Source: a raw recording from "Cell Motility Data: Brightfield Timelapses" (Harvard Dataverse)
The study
Human lung fibroblasts (CCL-151) were embedded in 3D light-crosslinked PEG-peptide hydrogels carrying the RGDS adhesion peptide, with 0 or 10 mM of a self-assembling collagen-mimetic peptide linker (CMP1a), to test how the matrix affects cell motility. Cell type, gel make-up and culture details are inferred from the authors' matching paper; the files give only day and peptide dose.

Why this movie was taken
It is one of a set with three gels per condition and two fields per gel, all imaged in one session; this is the 0 mM control, gel 1, field 2. It was not selected for any event. Grey is transmitted light (laser-scanned brightfield, 10x/0.3) with no fluorescent marker. There are 25 frames, 30 min apart, covering 0 to 12 h (about 24 to 36 h after encapsulation), at 37 C and 5% CO2, with no recorded stimulus. The field is 639 um wide (1.248 um per pixel). It is one fixed focal plane from a z-stack, so cells above or below are blurred and movement in depth is not followed. Drift is uncorrected: net about 10 um left and 10 um up, in steps of up to about 20 um; shared motion is not migration. Focus may drift, and background brightness can be uneven and change.

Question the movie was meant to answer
Do cells in the gel without collagen-mimetic peptide change shape or position over 12 h, and if so how, once shared drift is discounted?

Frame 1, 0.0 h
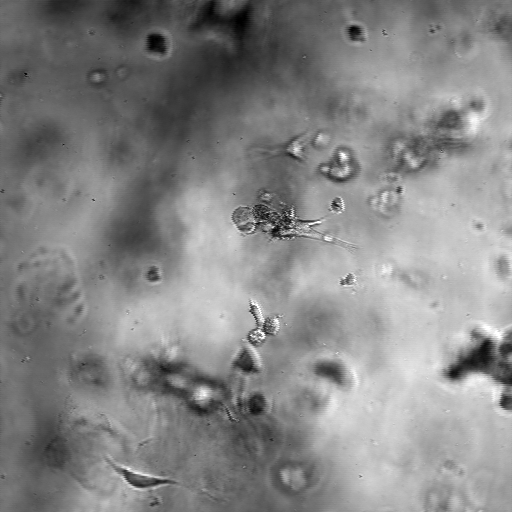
These are human lung fibroblasts sealed inside a synthetic PEG-peptide gel, where a cell can move only if it grips the network and gets past or through it. In other 3D gels, fibroblasts bind RGDS through integrins, push out actin- and microtubule-supported protrusions, pull with actomyosin, and make room by squeezing or by cutting degradable crosslinks with proteases. This control lacks the collagen-mimetic peptide, so the movie asks what RGDS and the basic network allow by themselves.

About a day after encapsulation, the population is mixed. A spindle-shaped cell near the lower edge has drawn out thin tapered processes at both ends, and a central cluster sends long forked extensions into the gel on one side; some cells have therefore already gained adhesion and space to spread. Near the cluster, a small cell body also trails fine processes. Many others remain rounded, singly or in clumps, and could be not yet spread, confined, or dying; without a viability marker I cannot tell. The granular, lumpy bodies in the cluster may include damaged cells or debris. The dark mass at the right edge and the crescent-shaped body lie outside focus, so their outlines are unreliable. One frame shows polarity, not movement; whether the extensions grow, retract or pull their cells along is still open.

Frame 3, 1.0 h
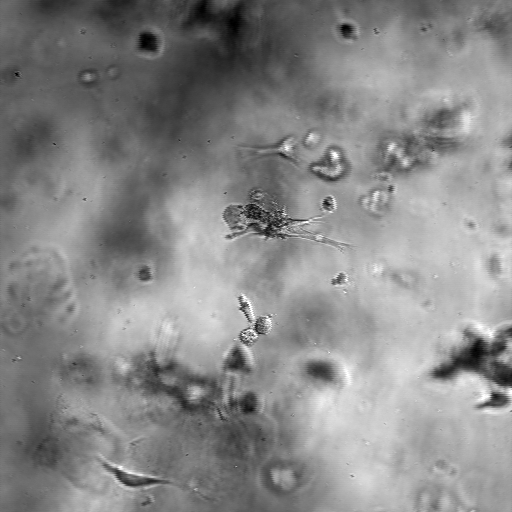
Fibroblasts in this gel are actively remodelling their shape, and the central cluster is now bipolar. After subtracting the shared drift, a new process emerges beneath its rounded end by 0.5 h and reaches roughly 30 µm by 1 h, opposite the forked extensions. Those hold their far tip nearly fixed, while the upper branch spreads toward the neighbouring small round cell. A fixed tip suggests anchorage to RGDS or to resistant gel, while the new arm probably reflects fresh actin-driven protrusion; neither adhesions nor actin are visible.

The lower lobe of the dark mass at the edge also extends a pointed process, mostly in the first half hour, with little further advance afterwards. So that body probably includes a living cell, although blur still limits its outline. The spindle-shaped cell keeps its form and place, as do most rounded cells. Protrusion is therefore running ahead of clear body migration. The crescent-shaped body becomes oval, but a depth change could explain that.

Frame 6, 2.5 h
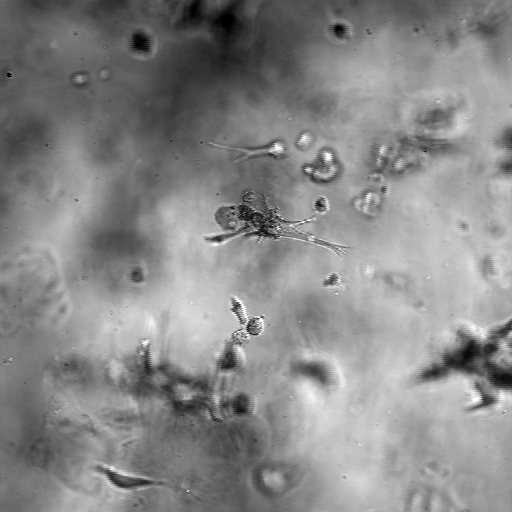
The small fibroblast above the central cluster is polarising. It was already forked on this side an hour ago; after subtracting drift, one prong of that fork now advances about 25 µm into the gel, fairly evenly over the 1.5 h, while the other prong holds as a side branch and the short processes on the opposite side disappear. Its rounded body barely moves, so this looks like front selection before translocation. Probably actin drives the tip, microtubules support the shaft, and actomyosin withdraws the other side. I earlier said this cell trails fine processes; the long one now looks like its advancing front.

The cluster's newer arm also lengthens steadily, by roughly 15 µm, and thickens near its end, while the forked tip opposite moves by less than 10 µm, consistent with longer-lasting anchorage. The dark mass pushes its upper process out by roughly 15 µm, supporting a living cell there. The spindle-shaped and most rounded cells stay in place: RGDS and the basic network allow some cells rapid protrusion, but bodies have not yet clearly followed.

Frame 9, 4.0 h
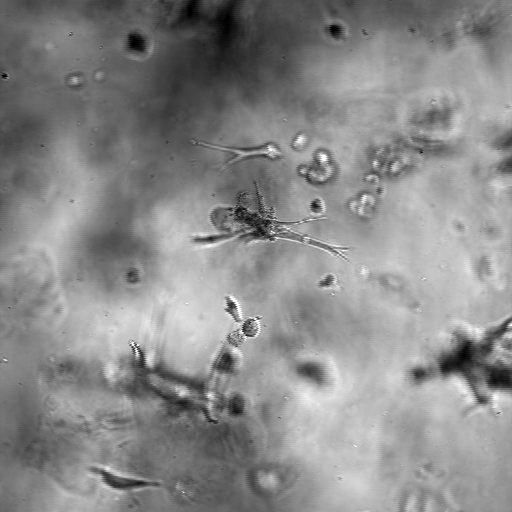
Several fibroblasts are now exploring the gel in more than one direction, while their bodies still stay behind. After subtracting drift, the small fibroblast above the cluster advances its leading process about another 15 µm, and the side branch lengthens by a similar amount. I called this front selection, but two growing branches suggest it has chosen a side without yet settling on one leading tip.

The cluster extends its lower arm roughly 12 µm and pushes out a thin upward spike. Its upper fork branch passes the small round cell, which does not respond, and the far fork also splays and advances, so I overstated lasting anchorage there.

A large blurred cell below now looks like a straighter, two-edged band between a fixed lower foot and a shifting upper tip. Actomyosin tension could straighten it, but movement in depth could too. The dark mass's upper process thins to a terminal knob, perhaps the start of retraction or a change of depth. The spindle-shaped and round cells stay put.

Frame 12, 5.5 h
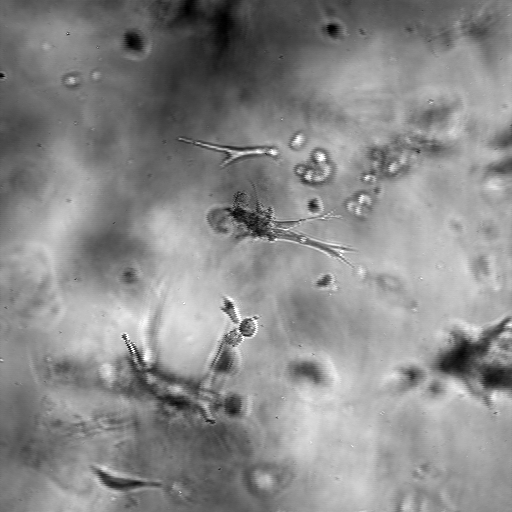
The central cluster is giving up one side and investing in the other. After subtracting drift, its lower arm, which had grown since the first hour, creeps on until 4.5 h, shortens by over 10 µm by 5 h, and is no longer visible at 5.5 h. Meanwhile its upper fork branch advances about 20 µm and splits, and the far tips gain about 10 µm. Probably adhesions failed and actomyosin pulled the arm back, but a small focus change at 5.5 h could exaggerate its final disappearance. The cluster's body still does not move, so this is repolarisation, not yet migration.

The small fibroblast lengthens its leading process by about 10 µm. Its side branch keeps reaching until 5.0 h, then draws back about 10 µm by 5.5 h, suggesting one tip is starting to dominate. Its rounded body narrows into the shaft by 5 h, although its rear barely shifts: the contents may be flowing forward, or the soma is flattening.

The large lower cell extends its upper tip about 10 µm. The dark mass's upper process has lost its visible shaft, leaving a blurred knob, and by 5.5 h a second, smaller blurred body stands just below the mass, where its edge had been pointed at 5.0 h. It could be a cell leaving the mass or the end of a process. Spindle-shaped and rounded cells remain essentially in place.

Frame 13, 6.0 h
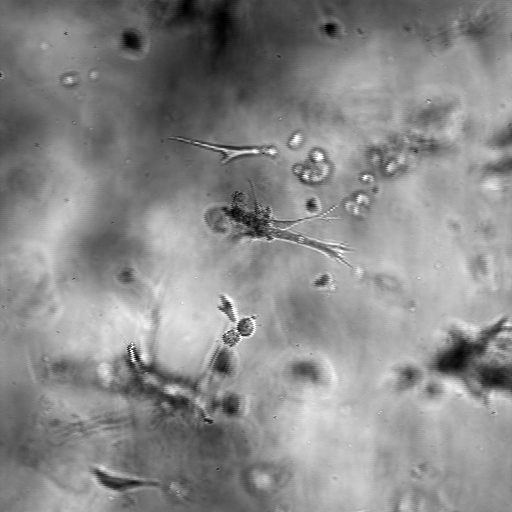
The large lower fibroblast now pulls back the upper tip it had extended by 5.5 h. After subtracting drift, that tip withdraws roughly 15 µm along its own path and becomes blunter, while the lower foot stays fixed. Probably the tip's adhesions let go and actomyosin shortened it. Some movement in depth remains possible, but the tip is still sharp, so defocus alone is unlikely. The earlier advance was thus a probe, not the start of migration.

The cluster keeps investing in its fork: one twig of the split upper branch grows about 15–20 µm toward the neighbouring rounded clump, while the other twig and far tips hold. The lower arm stays absent, which favours real retraction over a brief focus change.

The small fibroblast advances its leading process by nearly 10 µm as a thinner tip, while its side branch shortens slightly, strengthening the single-front reading. Its rear stays put, so it is still elongating rather than migrating. The spindle-shaped cell and most rounded cells remain unchanged.

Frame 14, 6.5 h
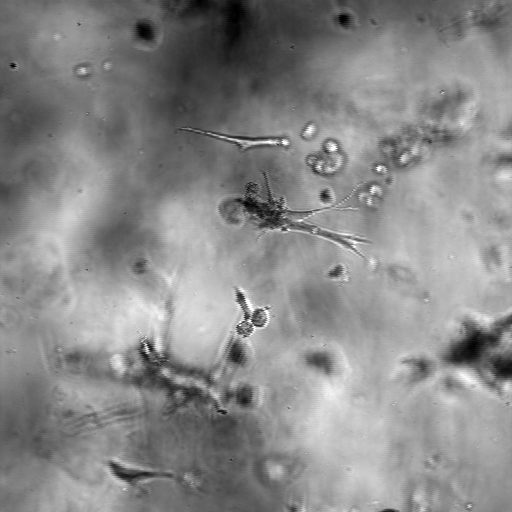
The small fibroblast is resolving its competition between fronts. Once a large shared shift of about 20 µm is removed, its side branch draws in by roughly 10 µm to a stub, while the leading tip gains only about 5 µm. Probably actomyosin is pulling the losing branch in and its contents are returning to the shaft. The rear stays put, so this is still polarisation without translocation.

The cluster keeps extending its fork: the upper twig advances another 15–20 µm alongside the rounded clump, whose cells show no clear response, while the far tips barely move. A short, fine spike now shows under the cluster near the old arm's side, either new probing or a thread brought into focus.

The large lower fibroblast has stopped retracting: its tip and foot hold, and a short side prong appears near the tip. In the trio above it, the elongated body loses a side barb and slims. The spindle-shaped cell draws in its fine process by a few micrometres and begins to bulge on its lower side. The dark mass's upper process remains as a separate blurred knob, and the small blurred body below the mass shifts about 7 µm and looks smeared, an early hint that it may be moving.

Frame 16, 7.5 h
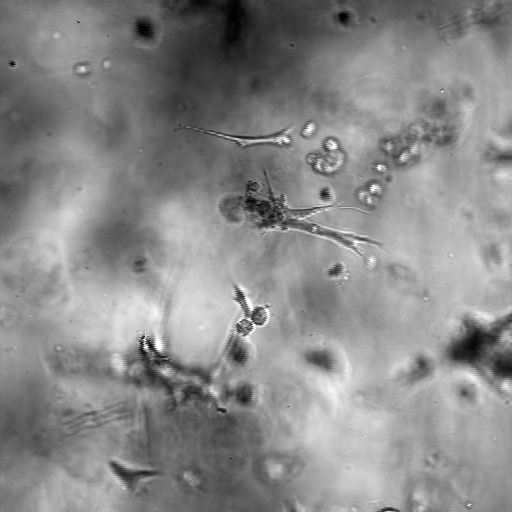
The central cluster is trading one probe for another. After subtracting drift, the upper twig that had grown along the rounded clump fades by 7.0 h and is gone at 7.5 h, while its sister twig lengthens by roughly 15 µm. The upper far tip gains a similar distance. Probably actomyosin withdrew the losing twig as actin growth continued elsewhere, though the thin twig could also have left the focal plane. The body still holds.

The small fibroblast now pushes a new process about 20 µm long from its rounded rear by 7.5 h, while its leading tip gains only a few micrometres. My single-front reading was therefore premature: its polarity is still open.

The spindle-shaped cell remodels throughout the hour: its long process shortens by 15–20 µm and a lower point grows, already obvious by 7.0 h, leaving it triangular. This shows live repolarisation without clear translocation.

The small blurred body below the dark mass moves away from it, about 16 µm by 7.0 h and 7 µm more by 7.5 h, as its smeared outline becomes a ringed round one. It keeps a similar blur while nearby blurred bodies stay put, so lateral movement is more likely than a pure change of depth. It may be a cell moving out of the mass, though its identity is unproven.

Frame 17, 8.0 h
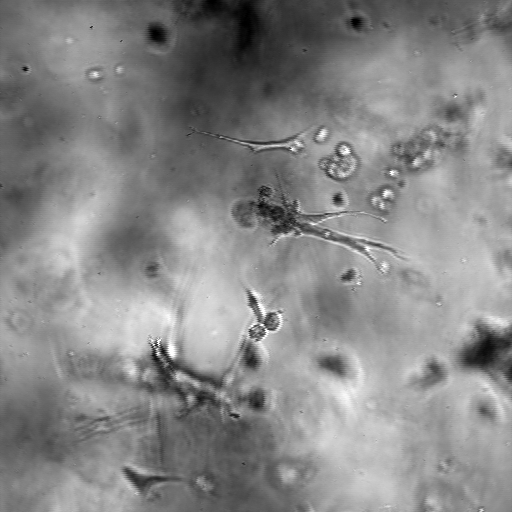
The small fibroblast is now putting its growth into the end that used to be its rear. After the large shared shift is removed, its new rear process lengthens by roughly 15 µm beside the neighbouring oval cell, while its long original process makes no measurable gain and the body stays put. This strengthens the reading of open polarity: actin assembly has probably shifted between ends, with the old tip still anchored.

The cluster probes both sides again. Its upper far tip advances nearly 20 µm and the lower one a little over 10 µm, reaching a small round body, and the surviving upper twig gains about 5 µm. A spike near the retracted arm's site lengthens by about 10 µm, which favours the new probing I suspected at 6.5 h.

The spindle-shaped cell regrows its long process by about 12 µm, so its shortening was partly reversible. In the trio, the elongated cell shows a faint thread ahead of its tip, perhaps a new filopodium-like probe. None of these in-focus cell bodies clearly translocates. The ringed body, by contrast, shifts about 18 µm farther from the dark mass, continuing in the same general direction.

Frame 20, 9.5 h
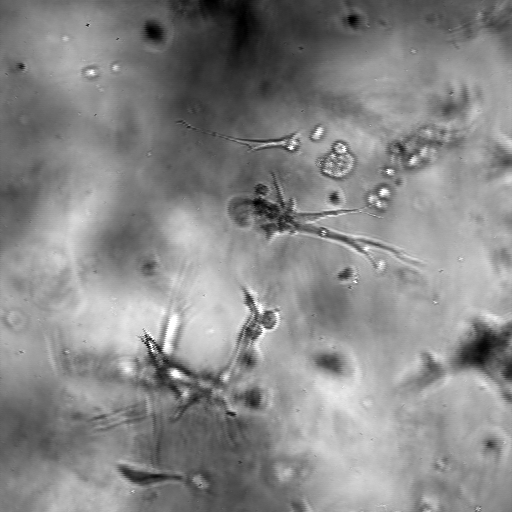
Fibroblast polarity is swinging back toward processes with earlier growth. After drift correction, the small fibroblast's new rear process thins by 9.0 h and has shortened by roughly 10 µm at 9.5 h, without disappearing, while its original tip advances about 12 µm, mostly by 9.5 h. Probably its ends compete for actin assembly and contractile pull; the soma stays put.

The cluster drives its upper far tip another 25 µm or so. The lower far tip slips just past the round body by 9.0 h, then draws back 10–15 µm and thins by 9.5 h. The upper twig also shows a fine side branch at the rounded clump, and the spike near the old arm shrinks to a stub.

The large lower fibroblast advances its upper tip about 10 µm. Its other arm now runs alongside the trio's round cell to the elongated cell's base, though overlap in depth could mimic contact. The spindle-shaped cell withdraws its lower point and regains its spindle form.

The ringed body keeps moving away from the dark mass, about 45 µm in 1.5 h, stretching along its path at 8.5 h and rounding again by 9.0 h. Its steady blur makes lateral translocation likely. The clump beside the small fibroblast merges from distinct lobes into a granular sphere with one smaller body attached.

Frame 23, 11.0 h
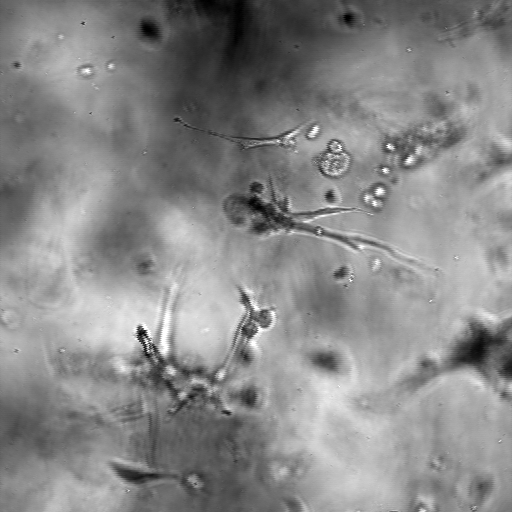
The central cluster is narrowing its fork to one dominant arm. After subtracting drift, its upper far tip advances another 25 µm or so, mostly by 10.5 h; the lower far branch withdraws from the small round body by 10.0 h, shows only as a faint thread at 10.5 h, and is a stub at 11.0 h. Meeting that body evidently made no lasting hold. Probably adhesions released and actomyosin retracted the branch. The upper twig also loses its fine side branch at the clump, while the soma stays put.

The small fibroblast switches ends again: its old rear process, still present as a thin remnant, reaches past the oval cell, gaining about 25 µm, mostly after 10.0 h, while the opposite tip stalls as a knob. Its rounded soma flattens and lengthens, so cell contents are probably spreading along a two-ended axis.

The ringed body that left the dark mass's side travels about 55 µm farther, fastest in the first half hour, and is now near the field's lower edge. Because it follows one continuous path at similar blur, it is the strongest candidate yet for translocation; two bodies trading places in depth is an unlikely explanation. Being out of focus, it could still be something other than a whole cell. The spindle-shaped cell extends its broad end only slightly.

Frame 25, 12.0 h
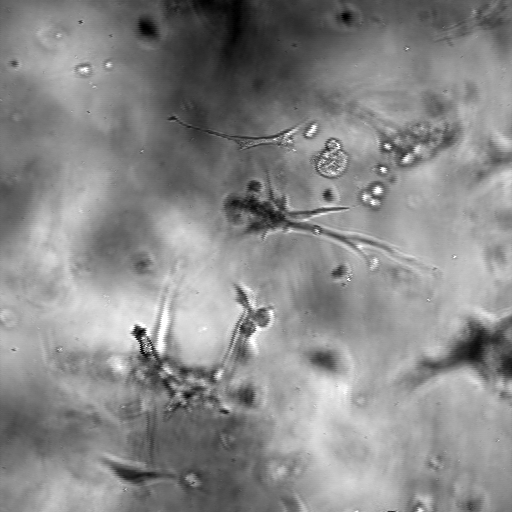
The central cluster is still redistributing its probes. After drift correction, its upper twig draws back about 25 µm from the rounded clump, at a steady pace across the hour, probably through adhesion release and actomyosin shortening. Meanwhile the lower far branch reappears as a thin thread at 11.5 h and thickens by 12.0 h, spanning roughly 20 µm to the small round body again, while the upper far tip holds. At 11.0 h I called one arm dominant, but the lower branch's return makes that premature.

The small fibroblast's soma thins into its arched shaft; its original tip gains about 5 µm at most and the other process holds. The spindle-shaped cell extends its broad end about 12 µm, with its body in place. The dark mass's upper process, long separated from it as a blurred knob, is joined to it again by a thickening bridge.

The ringed body moves on by nearly 30 µm and reaches the edge of the field. Since 5.5 h it has covered about 160 µm in a straight line, roughly 25 µm per hour. That looks fast for a fibroblast in a gel and its outline is unresolved, so a loose body or a process end remains possible.

Over 12 h, RGDS and the basic network supported repeated, reversible protrusion in several cells, but no in-focus cell body clearly migrated; many rounded cells barely changed.

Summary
Fibroblasts in this control gel can push processes through the network, presumably by gripping RGDS with integrins and balancing actin-driven growth against actomyosin pull. None of these molecules is labelled. At 0 h the population is mixed, with a few spread cells among many rounded ones. The central cluster grows a second arm from 0.5 h, withdraws it between 4.5 and 5.5 h, and builds its fork instead. By 12 h its upper far tip lies roughly 110 µm ahead of its start. Lesser branches grow, retract and sometimes return. The small fibroblast above, forked from the start, extends one prong from 1.0 h, draws in the other between 5.0 and 6.5 h, and grows from its former rear by 7.5 h. That process thins and partly shortens by 9.5 h, then regrows by 10.5 h. The spindle-shaped cell becomes triangular around 7.0–8.0 h, then recovers. Protrusion is thus vigorous and reversible, while in-focus bodies stay near their starting places. The exception is out of focus: a small ringed body appears beside the dark mass at 5.5 h and travels about 160 µm to the field's edge by 12 h. In fibrin gels too, fibroblasts can extend and retract processes without moving the body, perhaps for lack of traction [PMC4623072].

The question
Partly answered. Some cells clearly change shape without the collagen-mimetic peptide: they elongate, branch, retract and repolarise. Comparing 0, 4.0, 6.5, 8.0 and 12.0 h shows the small fibroblast more than doubling in length and the cluster replacing its lower arm with a longer fork. Once shared drift is removed, no in-focus cell body clearly changes position, and most rounded cells stay put. One blurred body does change position, along a continuous path of similar blur at about 25 µm per hour; neighbouring blurred bodies stay still, so depth change alone is unlikely, but whether it is a fibroblast is unknown. The gel does not forbid migration: in another control field (gel 3, field 2) an elongated cell lets go of a clump between 10.0 and 10.5 h and pulls its rear forward. One plane cannot exclude migration in depth, and one field cannot show what the peptide adds.

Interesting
1. The small fibroblast's ends take turns: the old rear grows at 7.5–8.0 h, the original tip at 9.0–9.5 h as the rear process shortens, and the rear again by 10.5 h. Its ends may compete for actin or tension and so stall migration. The pattern is fairly sure, the mechanism a guess. Test with an F-actin or RhoA reporter and mild myosin inhibition.

2. The ringed body leaves the dark mass's side and keeps going, with half-hour steps of 7–29 µm after 6.0 h. It may be a rounded migrating cell, a loose body in a fluid-filled space, or the end of an unseen process. That it moves is fairly sure; what it is, not. Test with z-stacks, membrane and nuclear dyes, and embedded beads.

3. The rounded clump beside the small fibroblast goes from several distinct bodies at 0 h to a granular sphere with a smaller one attached, mostly between 7 and 9 h. This could be compaction, engulfment or death, and refocusing contributes uncertainty; confidence is low. Test with membrane, nuclear and viability dyes in 3D.

